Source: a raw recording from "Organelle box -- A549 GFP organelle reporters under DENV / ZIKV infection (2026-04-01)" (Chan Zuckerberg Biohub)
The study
Live human A549 lung adenocarcinoma cells, each well carrying one GFP-tagged organelle marker (SEC61B, TOMM20, EEA1 or CLTA), were imaged every 6 h on a spinning-disk confocal. With the SEC61B marker there are two wells each of uninfected, dengue-virus and Zika-virus conditions.

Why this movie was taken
It is one of 18 dengue-condition fields with this marker (wells A3 and A4), collected for comparison with Zika and uninfected fields; it was not chosen for what it shows. This field is in well A3. Left: GFP-SEC61B, marking endoplasmic reticulum, as a maximum projection that may not span the cells' whole depth; gamma 0.7, fixed contrast, brightest parts can saturate. Right: label-free phase, one plane, reconstructed from brightfield. Four frames, at 0, 6, 12 and 18 h after the first; 0.352 µm per pixel. Filming began a few hours after virus was added; exact delay and dose are not given. No channel reports which cells are infected. Cells can move, divide or detach unseen between frames. Bleaching, drift and focus are uncorrected.

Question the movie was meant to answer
Do the ER marker's distribution and brightness, and the cells' shape and number, change over 18 h in a dengue-virus well, and does any change differ from that in uninfected or Zika-virus wells?

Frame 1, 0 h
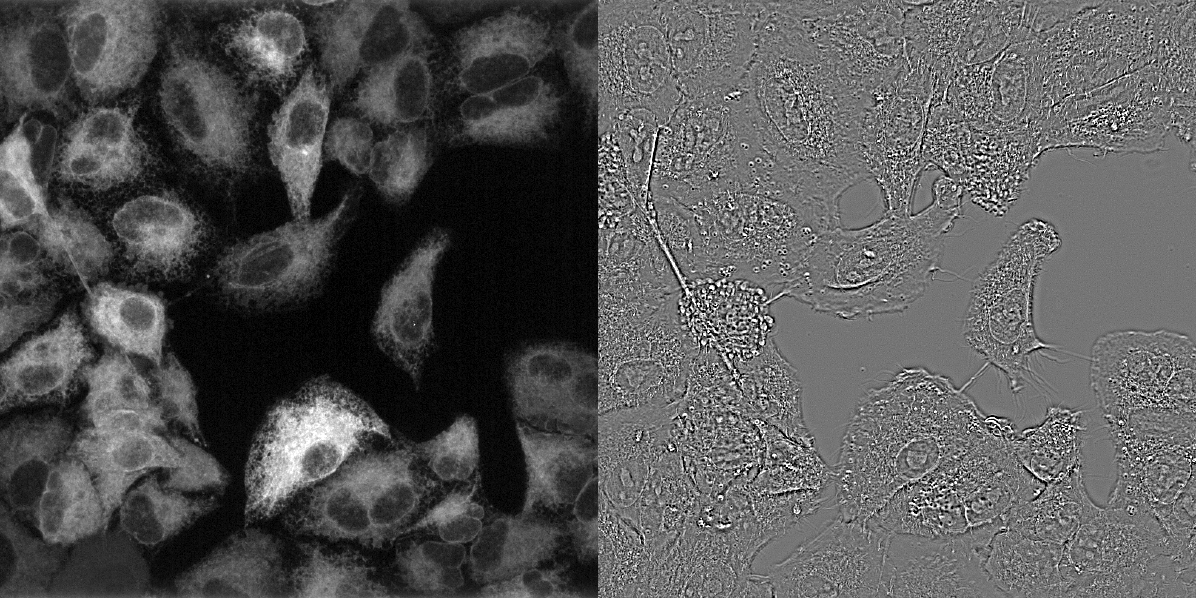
These A549 lung epithelial cells carry GFP on SEC61B, a small tail-anchored subunit of the Sec61 channel through which ribosomes feed new proteins into the endoplasmic reticulum (ER). The marker therefore outlines the whole ER, including the nuclear envelope continuous with it. Dengue virus depends on this organelle: from other work, its genome is translated into a polyprotein at the ER, its replication complexes sit in pockets of remodelled ER membrane, and new particles bud into the lumen. The experiment asks whether that use becomes visible as ER redistribution, brightness change or cell damage.

A few hours after virus addition, most cells still have an ordinary ER, dense around dark nuclei with sharp rims and thinning into a lacy network at the periphery. SEC61B signal differs greatly between neighbours; the brightest spread cell, bordering the gap, still has a reticular edge, so uneven reporter expression is a likely explanation. Cells form a patchy sheet around open space, where one elongated cell lies almost isolated, holding on by thin fibres. One compact cell with a knobbly surface already looks stressed or rounding, and its bright ER may partly reflect its thickness. Nothing here identifies infected cells, and this early, such differences probably predate any viral effect.

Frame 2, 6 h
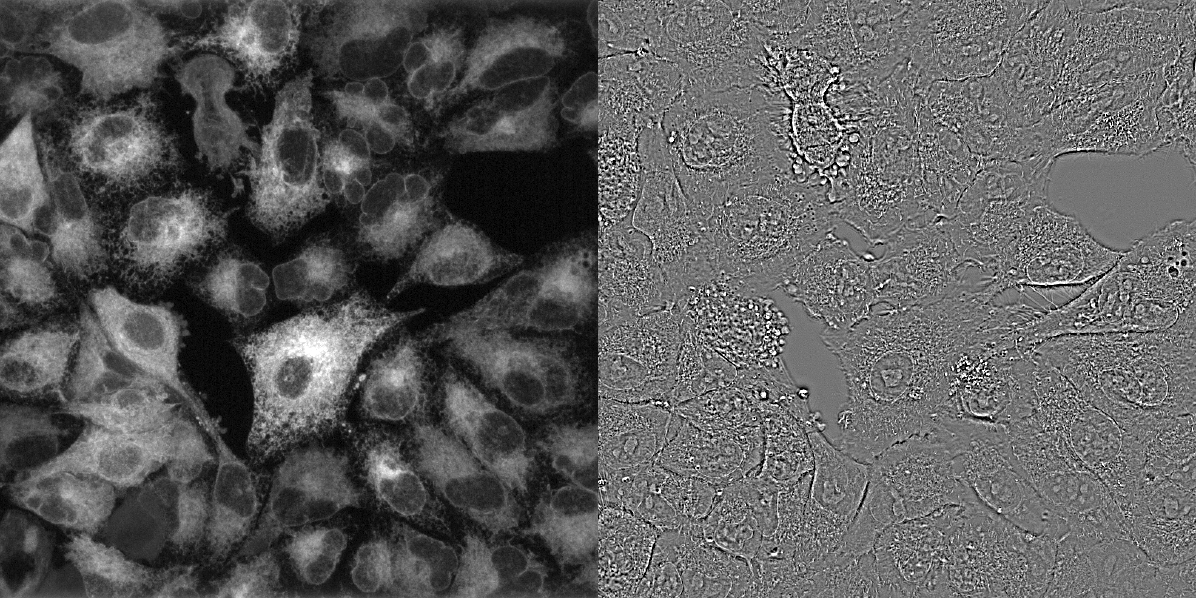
The sheet is closing its open space: cells bordering it spread and crawl inward, so bare area falls from about 14% to 3% of the field and only smaller gaps remain. Division may also contribute, but identities are uncertain across 6 h. What is probably the formerly isolated cell now lies among neighbours, and the brightest cell keeps a lacy ER, which supports uneven reporter expression over ER collapse.

Many cells show lobed nuclei, each lobe outlined by SEC61B in the nuclear envelope, and several gather dense ER on one side of the nucleus. In other work, dengue and Zika viruses concentrate ER into perinuclear replication compartments (PMC10754076), so early infection is possible. Neither feature is diagnostic here: both already existed in some cells at 0 h, and an uninfected field at the same time also has many lobed nuclei and one-sided ER. Lobing is therefore largely a habit of these A549 cells. Truly compact ER spots are still few, only slightly more than in uninfected fields.

Near the top, a blebbing, dumbbell-shaped cell with dim, smooth SEC61B signal is probably finishing cytokinesis; an uninfected well contains a very similar dumbbell, so virus is not needed to explain it, though dying cannot be excluded. The knobbly cell remains attached with a distinct nucleus, so it has not progressed to obvious death.

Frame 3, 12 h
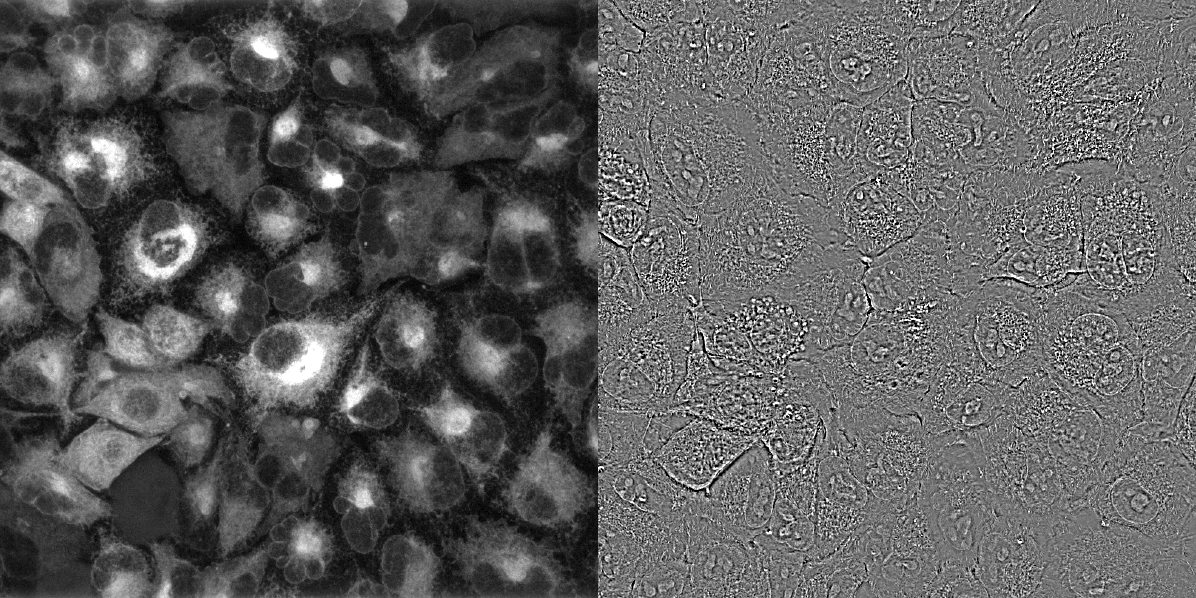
Many cells are now drawing their ER together into one compact, SEC61B-rich mass beside the nucleus, a clear step beyond the loose juxtanuclear haze at 6 h. Spots at least 2.5 times brighter than their surroundings rise from 9 to 31 in the field. The mass often sits in a hollow of the nucleus, with lobes arranged around it, and a thin lacy ER persists outside. The brightest cell shows the shift well: its ER was spread throughout at 6 h and is now concentrated along one side of the nucleus. In another cell it forms a thick ring whose mottled interior overlaps nucleolus-like bodies in phase, so the ring probably lies around or over part of the nucleus.

A field from the second dengue well shows the same change (39 spots), whereas two uninfected fields have 2 to 3 at this time and two Zika fields 6 to 8. This fits the perinuclear ER concentration reported for dengue and Zika viruses in other work (PMC10754076), although no readout shows which cells are infected. Mean SEC61B brightness over the field barely changes from 6 h, which favours relocation over a large rise in marker; clipped signal inside the masses could still hide some increase.

A lower-left group keeps smooth, even ER and round nuclei, so the response is uneven; perhaps those cells are uninfected or at another stage. The gaps have closed. A flat, dim cell lies where the blebbing dumbbell was, favouring division or recovery over death, if it is the same cell or a daughter. Widespread detachment is not evident.

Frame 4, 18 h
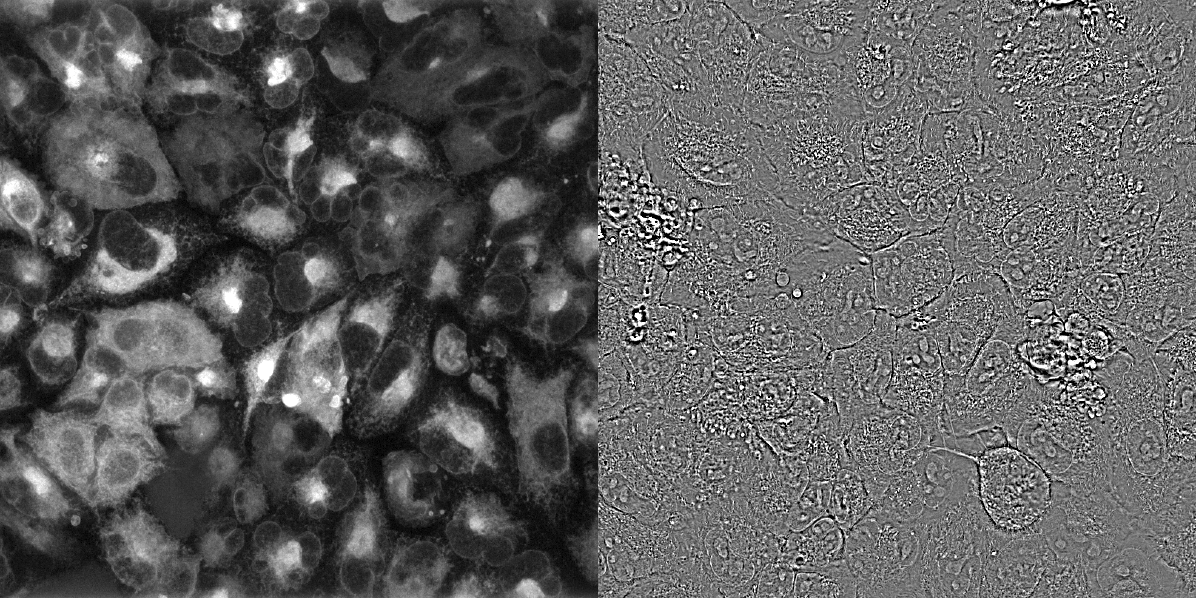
Some cells are now dying or breaking up, while the juxtanuclear ER masses persist and become slightly more numerous (40 compact spots against 31 at 12 h, of similar size). In phase, two clusters of coarse, refractile blebs have appeared, at the left edge and right of centre; SEC61B there outlines shrunken bodies and vesicle-like fragments, consistent with cells breaking up. Further coarse, refractile material is cut off by the top edge and has no clear SEC61B counterpart. A rounded cell lower down hangs on by retraction fibres, with its ER pushed into a crescent, so it could be detaching or entering mitosis.

The formerly brightest cell can no longer be identified with confidence. An angular cell with smooth ER and intense SEC61B globules lies near its place, but its nucleus looks intact in phase, and close neighbours include one with a lacy edge and a mass along its nucleus. Local ER vesiculation is possible in the angular cell; a collapse of the brightest cell's ER is not established.

Compact masses still sit in hollows of lobed nuclei. The former ring is probably now a crescent cupping a nucleus, which could mean the same ER wrap seen with the nucleus shifted rather than a new structure. The lower-left group keeps its even ER, so unevenness persists.

Late dengue injury would fit the deaths, but a Zika field also has a fragmenting cell at this time, and phototoxicity or ordinary turnover could contribute. Crowding alone does not explain the masses: an uninfected field that has become almost as confluent has only 2.

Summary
In A549 cells, SEC61B marks the ER membrane where host proteins are made, including the nuclear envelope. In other work, dengue virus uses the same membrane for translation, replication and budding, and concentrates ER beside the nucleus (PMC10754076). At 0 h most cells had an ER dense around the nucleus and lacy at the edge, with uneven reporter brightness, in a patchy sheet. By 6 h cells had spread into most of the open space, and some held denser ER to one side of the nucleus, as some uninfected cells also do. By 12 h the gaps had closed, and many cells had gathered SEC61B into one compact mass, often in a hollow of a lobed nucleus. At 18 h these masses persisted, and two blebbing clusters suggested cell breakup. A lower-left group kept an even ER. The masses are absent or rare in the uninfected fields compared, so dengue remodelling is the likely driver, but infection was never observed directly.

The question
Yes for ER distribution, partly for the rest. Compact ER spots in this field rise from 5 to 9, 31 and 40 over the four times. A field from the second dengue well does the same (3, 18, 39, 36), while two uninfected fields stay at 1 to 5 throughout and two Zika fields reach only 11. Crowding alone is not enough, because one uninfected field becomes almost confluent without masses. The comparison covers few fields, and the viral doses are unknown, so the weaker Zika response may reflect dose or timing. Mean SEC61B brightness over the field stays nearly level from 6 to 18 h, favouring redistribution, although clipped signal in the masses and bleaching could hide a change in total. Lobed nuclei are also common in uninfected fields, so lobing by itself is not a dengue effect. Fragmenting cells appear at 18 h here and in a Zika field, so they are not specific to dengue. Bare area falls from about 14% to 3% by 6 h and to none by 12 h, but uninfected fields also fill in; movement, division and loss cannot be separated, so net growth is uncertain.

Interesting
First, compact ER masses sit in hollows of lobed nuclei. The masses, or forces gathering them, may deepen the hollows; the pairing is clear, the cause uncertain because lobing occurs without virus. The gathering force is itself disputed: in A549 cells, one-sided clustering of West Nile and Zika replication vesicles needed microtubules (PMC13288479), whereas movement of Zika replication compartments in HeLa cells did not (PMC10754076). Minute-scale imaging with a lamin marker, early and late microtubule depolymerisation, and dsRNA or NS3 staining would test order and cause for dengue.

Second, the lower-left group keeps an even ER beside cells with masses, and a bright pair in the second dengue well also keeps a spread ER to 12 h. These cells may be uninfected, resistant or at another stage; I am fairly sure of the contrast, not of the reason or of each cell's identity. Staining the same field for viral envelope protein or RNA after filming would tell.

Third, a thick ER ring at 12 h probably becomes a crescent cupping a nucleus by 18 h. Nucleolus-like bodies lie within the ring, so it probably surrounds or overlies part of the nucleus, and the change may be a shift of the nucleus rather than a rebuilt mass. Frequent three-dimensional imaging with nuclear and Golgi markers, then electron microscopy of the same cell, could show what the ring enclosed.

